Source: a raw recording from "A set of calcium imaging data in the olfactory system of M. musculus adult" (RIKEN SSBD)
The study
In vivo two-photon GCaMP imaging of the adult mouse olfactory system (sensory neurons, their axon terminals in glomeruli, mitral/tufted cells), comparing activity during different nasal airflows and during odors at several dilutions.

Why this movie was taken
It is one trial of many, from the mitral/tufted cell recordings (dendrites in glomeruli, inferred), with odor 'Hex' (hexanoic acid or hexanal) 1:100 and periodic airflow, one artificial sniff per 0.6 s. A similar trial used continuous airflow. Odor, dilution and airflow are inferred from labels (airflow also from the series' signals). GCaMP brightens when calcium rises; the variant is not recorded. Both panels show the same 509 x 24 µm strip. Top: gray fluorescence. Bottom: dF/F against the mean of 47-52 s; black no change, red +30%, yellow +80%, white +150% or more, blue -25%, cyan -50%. 207 frames, 0.106 s apart, each the mean of 3 scans, cover 47.0-68.8 s of a 76 s recording. Odor onset at about 54 s is inferred, not recorded; odor end is unknown. No motion or bleaching correction, so shifts of tissue or focus can mimic signal changes. The trial was not chosen for its content and may be uneventful.

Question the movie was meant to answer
Does calcium signal in the strip change with the sniff cycle or around the inferred odor time, and where?

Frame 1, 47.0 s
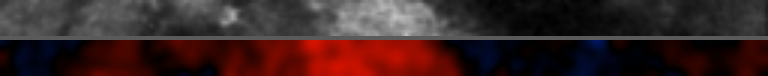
The strip most likely crosses several glomeruli of the olfactory bulb, the neuropil balls where axons of sensory neurons expressing one receptor type converge on the apical dendritic tufts of mitral and tufted cells. Sensory axons release glutamate there, the tufts depolarise, and calcium enters through voltage-gated channels and NMDA receptors; GCaMP in the tufts reports that rise. Juxtaglomerular interneurons shape and limit the response. In other work, many olfactory sensory neurons also respond to the pressure of airflow, so each sniff can drive glomeruli even without odor. This trial pulses air through the nose every 0.6 s, then adds Hex at about 54 s (inferred), asking which glomeruli follow airflow, odor or both.

Before odor, activity is already uneven. The brightest patch, probably one glomerulus packed with labelled dendrites, sits roughly 25-30% above its own 47-52 s average, and the elevation spills into the adjoining neuropil on one side. The dim tissue on its other side, probably sparsely labelled, stays near or slightly below average. The mitral/tufted tufts in this glomerulus are therefore probably caught at a high point of a sniff-driven or spontaneous calcium fluctuation. One frame cannot separate these, or exclude a focus shift; a repeat every 0.6 s would favour airflow.

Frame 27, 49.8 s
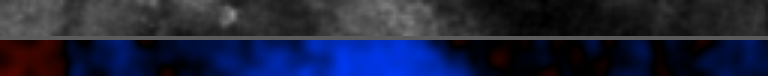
The main glomerulus is cycling, with its mitral/tufted tufts swinging between about 20-25% above and 20-25% below their mean. Calcium falls by 47.4 s, peaks again at 47.6 s and then at 48.2, 48.8 and 49.4 s, with a trough between each pair; 48.4 s is already on a falling side and 49.8 s is another trough. These highs recur every 0.6 s without a missed cycle, so airflow-driven glutamate release from sensory axons is now the likelier cause, followed by calcium clearance between sniffs.

Glomeruli keep different timing. At the strip's end beyond the small bright structure, probably a cell body, neuropil rises by about 10% at 48.0, 48.5 and 49.8 s, while the main glomerulus is low. The neighbour beside it follows each main peak about 0.1 s late, most clearly at 48.4 and 48.9 s. Different receptor inputs or inhibition could set such delays. These opposite signs and the unmoved dendritic texture argue against a simple focus shift.

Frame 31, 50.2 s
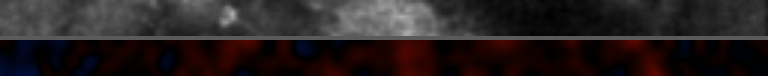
The main glomerulus goes through the active part of another cycle, best explained by one sniff driving its sensory axons to release glutamate onto the mitral/tufted tufts. From the 49.8 s trough, calcium recovers only slightly by 49.9 s, jumps to about 20-25% above the mean by 50.0 s, holds through 50.1 s and is nearly back to the mean at 50.2 s. This high comes two sniff periods after the 48.8 s one and five after 47.0 s, strengthening the airflow reading. Odor is not yet expected.

Different timing also repeats. The end neuropil is raised while the main glomerulus is low, then dips below its mean by 50.1-50.2 s; its neighbour turns positive only at 50.1 s, about one frame after the main glomerulus. Distinct receptor inputs or local inhibition could explain this. The fall within about 0.1 s is quick for many GCaMP variants, so sniff-locked tissue movement may add to the signal, although the dendritic texture stays in place.

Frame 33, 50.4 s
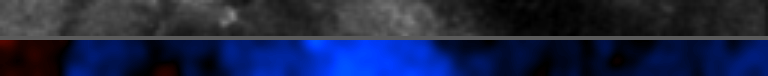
The main glomerulus completes its sniff cycle, its mitral/tufted tufts returning to a calcium trough as airflow-driven glutamate release presumably wanes and pumps and exchangers clear calcium. Fluorescence passes from near the mean at 50.2 s to about 15% below at 50.3 s and 25% below at 50.4 s, 0.6 s after the 49.8 s trough. This low-high-low sequence, followed closely in time, is the strongest support yet for the airflow rhythm. Being below the mean need not signify inhibition, because that mean includes the sniff peaks.

The neighbour next to the end neuropil and the dim tissue beyond the main glomerulus also dip, by roughly 10% or less, whereas the end neuropil recovers from slightly below its mean to slightly above. Its opposite phase therefore recurs, probably from later sensory input or different local inhibition, and argues against uniform dimming. The weak, widespread dip could still include out-of-focus signal or sniff-linked movement. Odor is not yet expected.

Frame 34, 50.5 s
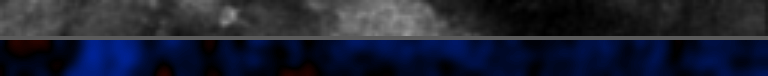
The main glomerulus leaves its trough and starts the next sniff cycle, its mitral/tufted tufts probably receiving a new burst of glutamate from airflow-driven sensory axons. Fluorescence recovers within one frame from about 25% below its mean to only about 5% below. The turn comes where a 0.6 s rhythm predicts it, but it has not yet gone above the mean, so the peak is still to come.

The recovery is local. The neighbour beside the end neuropil stays about 10-15% below its mean, perhaps slightly lower than before, as expected if it follows the main glomerulus with a delay from its own receptor input or inhibition. The end neuropil loses most of its small rise, again moving opposite to the main glomerulus.

Covering about half of the swing in 0.1 s is within reach of GCaMP, whose common variants half-rise in about that time (PMC10060165). The glomerulus and the probable cell body stay in place to a fraction of a micrometre, so movement within the plane is too small to explain the rise.

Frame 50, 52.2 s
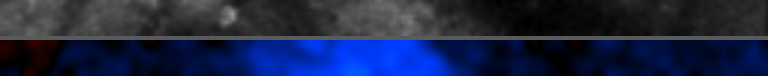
The main glomerulus keeps following the 0.6 s airflow rhythm, its mitral/tufted tufts probably receiving a burst of glutamate from sensory axons with each sniff. Calcium is lowest at 51.0, 51.6 and 52.2 s, about 20-25% below the mean, and highest at 50.6, 51.2 and 51.9 s, about 15-20% above. The smaller value at 51.3 s belongs to the falling side of the 51.2 s peak rather than to a weaker response.

The neighbour again lags by about 0.1 s, and its peaks vary more: they reach only about 5-7% above the mean at 50.7 and 51.3 s, then about 17% at 52.0 s, when the main glomerulus is already back near its mean. A single sniff can therefore drive it harder before odor, perhaps through variable sensory input or local inhibition. The end neuropil stays roughly opposite, low at 51.3 and 51.9 s and raised by about 10% at 51.6 s. Distinct receptor inputs or inhibition could set this order. Odor is not yet expected.

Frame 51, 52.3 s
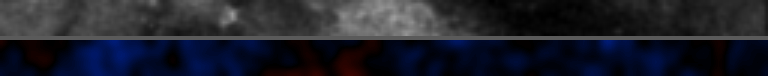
The main glomerulus starts another sniff cycle, its mitral/tufted tufts probably depolarised by fresh glutamate release from airflow-driven sensory axons. Fluorescence climbs within one frame from about 20-25% below its mean to near it, closely repeating the turn at 50.5 s, three sniff periods earlier. That is what a 0.6 s airflow rhythm predicts, with the peak still to come; odor is not yet expected.

The recovery is slightly uneven: the side facing the probable cell body, with its adjoining neuropil, is already at or just above the mean, while the far side is a few points below. Tufts there may receive input marginally earlier, or a second glomerulus may overlap this one. The neighbour stays about 10% below its mean, perhaps lower than before, and the end neuropil loses most of its small rise, so the lag and opposite phase recur. The tissue barely moves with the sniff, so in-plane movement is unlikely to produce this change.

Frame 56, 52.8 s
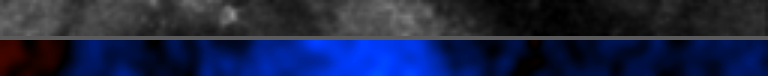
The main glomerulus completes one full sniff cycle, best explained by airflow-driven sensory axons releasing glutamate onto its mitral/tufted tufts, followed by calcium clearance. Calcium goes from near the mean at 52.3 s to roughly 20% above at 52.4 s, declines slightly at 52.5 s, crosses the mean at 52.6 s and reaches about 25% below by 52.8 s, 0.6 s after the 52.2 s trough. The rise is faster than the fall, as expected of brief calcium entry and slower removal, although sniff-locked movement could still contribute.

The order across tissue is now clearer. The neuropil toward the probable cell body, which led at 52.3 s, also dips by 52.6 s, while the glomerulus's far edge and the dim tissue beyond remain near or slightly above their means. The neighbour peaks weakly at 52.5 s, one frame late, and the end neuropil is low at 52.5-52.6 s and raised at 52.7-52.8 s. Staggered receptor input or local inhibition could produce this sequence. Odor is not yet expected.

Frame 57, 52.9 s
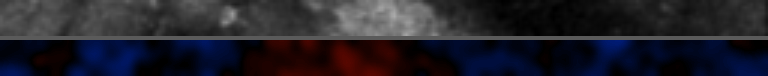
The main glomerulus begins its next sniff cycle, its mitral/tufted tufts probably depolarised by another burst of glutamate from airflow-driven sensory axons. In one frame, its fluorescence goes from about 25% below its mean to near the mean or as much as 10% above it. The same turn came at 52.3 s, but this time it has climbed slightly further. Six frames last a little longer than one 0.6 s sniff, so this frame probably samples a slightly later point on the rise, and a stronger response need not be assumed.

The lopsided start also repeats: the side facing the probable cell body, with its adjoining neuropil, is already positive while the far side is only at the mean. This strengthens the case for earlier input there or an overlapping second glomerulus. The neighbour remains around 10% low, the end neuropil loses most of its rise, and the dim tissue stays slightly low. Sniff-locked movement would recur just as faithfully, so repetition alone cannot exclude it.

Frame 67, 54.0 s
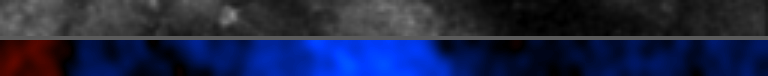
The system still follows airflow, and the neighbour takes one of its occasional stronger sniff responses. Its mitral/tufted tufts, slightly raised at 53.1 s and about 10% low at 53.5 s, reach about 17% above their mean at 53.7 s, remain raised at 53.8 s, then drop below it by 54.0 s. Similar peaks came at 47.1 and 52.0 s, well before the inferred odor, and the delay behind the main glomerulus is the usual 0.1 s. Variable sensory input or inhibition therefore explains it as well as a first trace of Hex would; repetition on the next sniffs would favour odor.

The main glomerulus keeps cycling, with highs of only about 8-13% at 53.0 and 53.6 s, probably because the frames straddle these peaks. At 54.0 s it is about 25% below its mean, the same depth as earlier troughs, so no added inhibition is needed. The end neuropil again moves oppositely, slightly low at 53.7-53.8 s and raised by nearly 10% at 54.0 s. The neighbour's rise stays within its own borders, which argues against uniform brightening.

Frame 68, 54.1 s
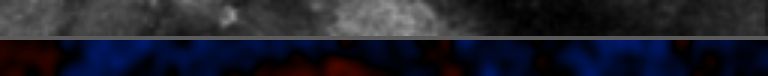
The main glomerulus turns upward into its next sniff cycle, its mitral/tufted tufts probably receiving new glutamate from airflow-driven sensory axons. Within one frame it recovers from about 25% below its mean to near it, two sniff periods after the same turn at 52.9 s. The side facing the probable cell body is again level with or just ahead of the far side, a difference of only a point or two here.

The neighbour remains about 7% low, and the end neuropil loses part of its rise. Since the neighbour usually lags, this is too early to tell whether its rise at 53.7-53.8 s will repeat; a response near 54.3-54.4 s would favour Hex.

The glomerulus's fine detail becomes clearer as the tufts brighten, while the probable cell body keeps its position and texture. A general focus shift is therefore unlikely to account for the cycle.

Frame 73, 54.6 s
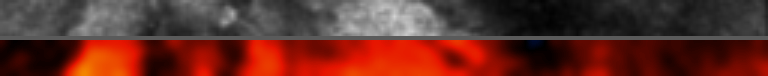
The odor response probably begins here: Hex most likely recruits sensory axons in several glomeruli at once, and their glutamate release depolarises the mitral/tufted tufts strongly on top of the sniff rhythm. The main glomerulus first runs an ordinary sniff, about 15% above its mean at 54.2 s and falling to about 15% below by 54.5 s. At 54.6 s, where its rhythm predicts the trough itself, it instead jumps to about 33% above, so the new drive cuts across the sniff cycle.

The neighbour, usually weak and late, goes from just below its mean to about 40% above in that same frame. A patch between the main glomerulus and the probable cell body also rises by about a third, perhaps a separate glomerulus, while the end neuropil barely changes and the dim tissue rises weakly. This uneven pattern with stable borders favours receptor-specific input over movement, though one frame cannot settle it.

The neighbour's 53.7-53.8 s rise did not recur at 54.3-54.4 s, so it was probably an ordinary sniff response rather than the start of sustained Hex drive.

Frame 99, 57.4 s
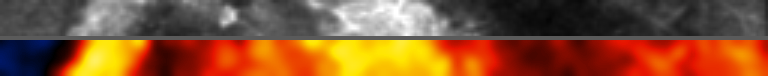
Hex probably drives the glomeruli hard from the first sniff, and each bout of glutamate release from sensory axons leaves calcium that the mitral/tufted tufts clear only partly before the next. The neighbour responds fastest, leaping from about 40% above its mean at 54.6 s to about 140% at 54.7 s. The main glomerulus builds over several sniffs, peaking near 80% at 54.9 s and about 95-100% from 55.5 to 56.6 s. Between peaks it falls to 30-45%, so about half or more of each rise is removed within a sniff. Odor reaching the receptors in pulses, as well as airflow itself, could set this rhythm.

Glomeruli adapt differently. The main glomerulus still peaks near 90% at 57.3 s, whereas the neighbour's peaks decline to 110% at 55.6 s and 75-80% by 57.4 s. The far end of the dim tissue rises to about 120% at 55.4 s and declines to peaks near 75%. Receptor affinity, sensory adaptation or inhibition could explain this.

That far end, barely active at 54.6 s, now reveals fine dendrites and probably another responsive glomerulus, so my "dim tissue" is not uniform. It also begins to peak slightly before the main glomerulus. The end neuropil sinks only about 5-8% below its mean and nearly loses its sniff swings, possibly through lateral inhibition. Such different courses within steady borders argue against movement as the main cause.

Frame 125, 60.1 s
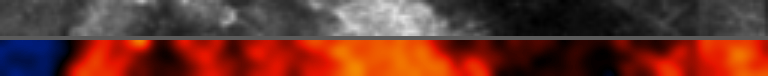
Hex still appears to drive the glomeruli, and each sniff shows clear calcium removal between bursts. The neighbour swings about 50 points or more per sniff, from peaks near 70-85% above its mean (57.9, 58.5, 59.2 and 59.8 s) to troughs near 20% (57.7, 58.2, 58.8 and 59.5 s). The main glomerulus cycles too, leading the neighbour by about 0.1 s, and troughs at about 35-45%. At 58.3 s it is already back near 75% while the neighbour is still low, and by 58.7 s it is in its next trough.

At matched sniff phase, 57.4 against 59.2 s and 58.3 against 60.1 s, the neighbour holds while the main glomerulus loses about 15-25 points and the far end about 15. The main glomerulus's peaks shrink from about 90% to 63% by 59.7 s, but its troughs barely change, so the part renewed with each sniff is what weakens. Slower sensory adaptation, growing juxtaglomerular inhibition or fading odor could do this. The far end now peaks when the neighbour is lowest, as at 58.2 and 58.8 s, so its input or inhibition has slipped to an earlier part of the sniff. The end neuropil stays about 5-10% below its mean with almost no swing, consistent with lateral inhibition.

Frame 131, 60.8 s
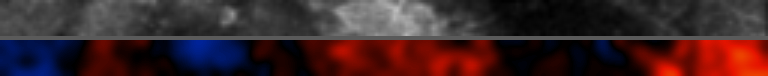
The mitral/tufted tufts take up calcium for one more sniff, then most of the strip loses it further than at the same sniff phase 0.6 s earlier, so Hex drive is probably weakening. The neighbour climbs from about 30% above its mean at 60.1 s to 65% at 60.3 s, then falls to below 10% by 60.8 s, when a repeat should be about to rise again. The main glomerulus peaks more gently, near 57% at 60.3 s and later in the sniff than before. It sinks to about 15% at 60.8 s, where its earlier rhythm predicts a high. Odor ending, adaptation of sensory axons or juxtaglomerular inhibition could each explain this, and the next sniff will test it.

Neuropil between the neighbour and the probable cell body goes from about 25% above to 5-10% below its mean, which is no deeper than its ordinary trough without odor. The far end opposes the others, dipping to about 25% at 60.3-60.4 s and recovering to 35-40% by 60.6 s. That difference in sniff timing argues against uniform dimming.

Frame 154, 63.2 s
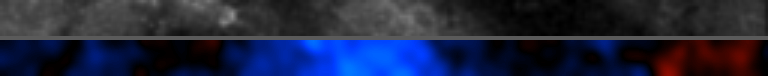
Most of the strip probably loses its Hex drive, so the mitral/tufted tufts fall back toward their original mean or below. The neighbour is already about 5% low at 61.2 s and never regains its odor response. The main glomerulus keeps a sniff rhythm on a falling level, with peaks of about 54, 30 and 14% above its mean at 61.1, 61.7 and 62.3 s, and only 7% below it at 62.9 s. Its troughs fall from about 3% above at 61.4 s to nearly 30% below at 63.2 s. Odor ending is the likeliest cause, but strong adaptation remains possible.

The rhythm itself has reversed. The main glomerulus and the far end now rise together with the end neuropil, about half a sniff away from where the main glomerulus peaked before odor, while the neighbour keeps its old timing. Each airflow pulse may now suppress rather than excite these tufts, as clean-air inhalation occasionally lowers glutamate release in other work (PMC8059884), or lingering odor may reach their receptors at another point in the flow.

The far end declines more slowly, still reaching about 25% at 63.0 s, probably from lingering receptor input or slower clearance. The end neuropil's persistent dip lifts from about 61.0 s and its swings return, as release from lateral inhibition would predict. The probable cell body keeps its sharpness, so strip-wide focus loss is unlikely.

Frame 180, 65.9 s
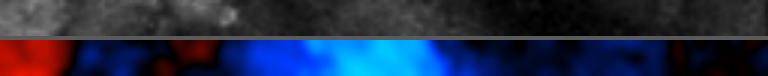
The main glomerulus sinks into a lasting depression after the probable end of Hex, and its mitral/tufted tufts gradually stop following the sniffs. Two or three more small rises, at 63.5 s and barely at 64.7 s, still coincide with those of the end neuropil, so the reversed timing persists until the rhythm fades. The main glomerulus falls from about 27% below its mean at 63.2 s to 39% at 65.0 s and 42% at 65.9 s, and from 65.0 s its sniff-linked change is about two points, whereas before odor it swung about 45. Its troughs then reached only 20-25% below, so the tufts have probably lost tonic calcium as well as sniff-driven entry. Adapted sensory axons, presynaptic GABA inhibition or mitral/tufted hyperpolarisation could explain this. In other work, suppressed mitral/tufted calcium nearly always came with reduced glutamate input (PMC8059884), which favours weaker excitation.

Elsewhere the neighbour stays close to baseline with its old timing, and the far end's lingering response fades by 65.0 s. The end neuropil swings more than before odor, reaching about 25% above its mean at 65.8-65.9 s, perhaps as inhibition lifts. The probable cell body keeps its place and texture, so strip-wide defocus is unlikely, though local tissue shift remains possible.

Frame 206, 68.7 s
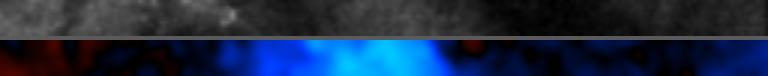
The main glomerulus shows no clear recovery from its post-odor depression, and its mitral/tufted tufts stay about 40-46% below their mean with only a few points of variation. Before odor it swung about 45 points with every sniff, so airflow-driven calcium entry is probably still suppressed. Adapted sensory axons or lasting inhibition could do this. The depression keeps its borders while the probable cell body beside it stays in focus, as glomerulus-specific suppression would, though a local tissue shift cannot be fully excluded.

Airflow itself probably continues, because the other neuropil keeps its pre-odor timing. The end neuropil rises with each sniff, at 65.9, 66.5, 67.1, 67.7 and 68.3 s, and is low at 66.9 and 68.7 s, near the neighbour's small highs. Its peaks vary from about 25% down to 10-15%, so my suggestion that lifting inhibition was raising it is not supported by a lasting trend. The far end slips about 10% below its mean, with no odor response left.

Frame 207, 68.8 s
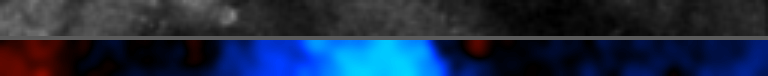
The sniff rhythm continues in the end neuropil, where sensory axons probably deliver a new burst of glutamate to the mitral/tufted tufts. Its calcium signal goes from close to its mean to about 10% above in one frame, just before the 68.9 s high that the earlier 0.6 s timing predicts. The neighbour, which had climbed from about 10% low at 68.4 s to its mean at 68.7 s, stops rising and settles at or just below it, so the opposite phase seen before odor has survived Hex.

The main glomerulus does not join in. Its tufts stay just over 40% below their mean, changing by only a couple of points at a phase where before odor they fell visibly from one frame to the next. Airflow therefore probably still reaches the nose, while this glomerulus and the neuropil adjoining it remain suppressed, through adapted axons or lasting inhibition. The probable cell body stays in place and in focus, so whole-field movement is an unlikely cause, though a local shift cannot be fully excluded.

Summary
Olfactory sensory axons excite mitral/tufted dendrites within glomeruli by releasing glutamate, and GCaMP reports the resulting dendritic calcium. Before odor (47.0-54.5 s), the main glomerulus followed every 0.6 s airflow pulse, swinging between about 20% above and 25% below its mean. The neighbour followed weakly and about 0.1 s late, with occasional stronger peaks, and the end neuropil ran roughly opposite.

From 54.6 s, Hex probably recruited more sensory input. The neighbour leapt to about 140% above its mean at 54.7 s, the main glomerulus built to 95-100% by 55.5-56.6 s, and the far end of the dim tissue reached 120%. The end neuropil sank 5-10% and nearly lost its swings, possibly through lateral inhibition. Each sniff cleared about half of the calcium before the next rise.

The responses weakened unevenly and collapsed from about 60.8 s, probably because odor ended or the axons adapted. From about 61 s the main glomerulus and far end still cycled, but at roughly half a sniff from their earlier timing. By 65.0-68.8 s the main glomerulus lay 40-45% below its mean and barely followed sniffs, while the end neuropil kept its rhythm.

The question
Yes: signal changes with both the sniff cycle and the inferred odor time. Sniff-locked change is clearest in the main glomerulus, in every cycle before odor, and weaker, with other timing, in the neighbour and end neuropil. In the continuous-airflow trial of the same strip the main glomerulus has almost no 0.6 s rhythm before odor, so pulsed airflow is its likely source. The larger, sustained change begins at 54.6 s in the main glomerulus and neighbour and soon includes the far end.

The continuous trial responds in the same frame, which supports the inferred odor time, and it also cycles every 0.6 s during odor. The odor-period swings may therefore come from pulsed odor delivery as much as from airflow. Odor onset was not recorded and there is no odor-free control. In-plane movement with the sniff is only about 0.1 µm, so it is unlikely to explain the rhythm or the odor rise.

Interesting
1. The main glomerulus stays depressed from 65.0 s and nearly loses its sniff response. A depression of about 25%, with slight late recovery, also follows odor in the continuous trial, so it recurs without airflow pulses. Adapted axons, presynaptic GABA inhibition or mitral/tufted hyperpolarisation could do this; suppressed mitral/tufted calcium has elsewhere accompanied reduced glutamate input (PMC8059884). I am fairly sure of the signal loss and unsure of the cause. Longer recordings with a calcium-independent reference dye, axon or glutamate imaging and GABA-B block would test it.

2. Glomeruli keep different sniff timing, and this timing can change. The neighbour and end neuropil keep theirs throughout, whereas the far end slips earlier during Hex and the main glomerulus shifts by about half a sniff after it. Each clean-air pulse may then suppress it, or lingering odor may arrive at another point in the flow. I am fairly sure of the shift, since the end neuropil serves as a clock in the same frames, and unsure of the cause. Recorded airflow and odor, and repeated trials with altered sniff rates, would help.

3. Responses decline differently: by 57.4 s the neighbour and far end have dropped while the main glomerulus holds, and by 60.1 s the main glomerulus drops while the neighbour holds. Receptor affinity, adaptation or inhibition may differ. I am moderately sure, from one trial. Repeated trials across dilutions, with measured odor timing and paired axon and dendrite imaging, would separate these.

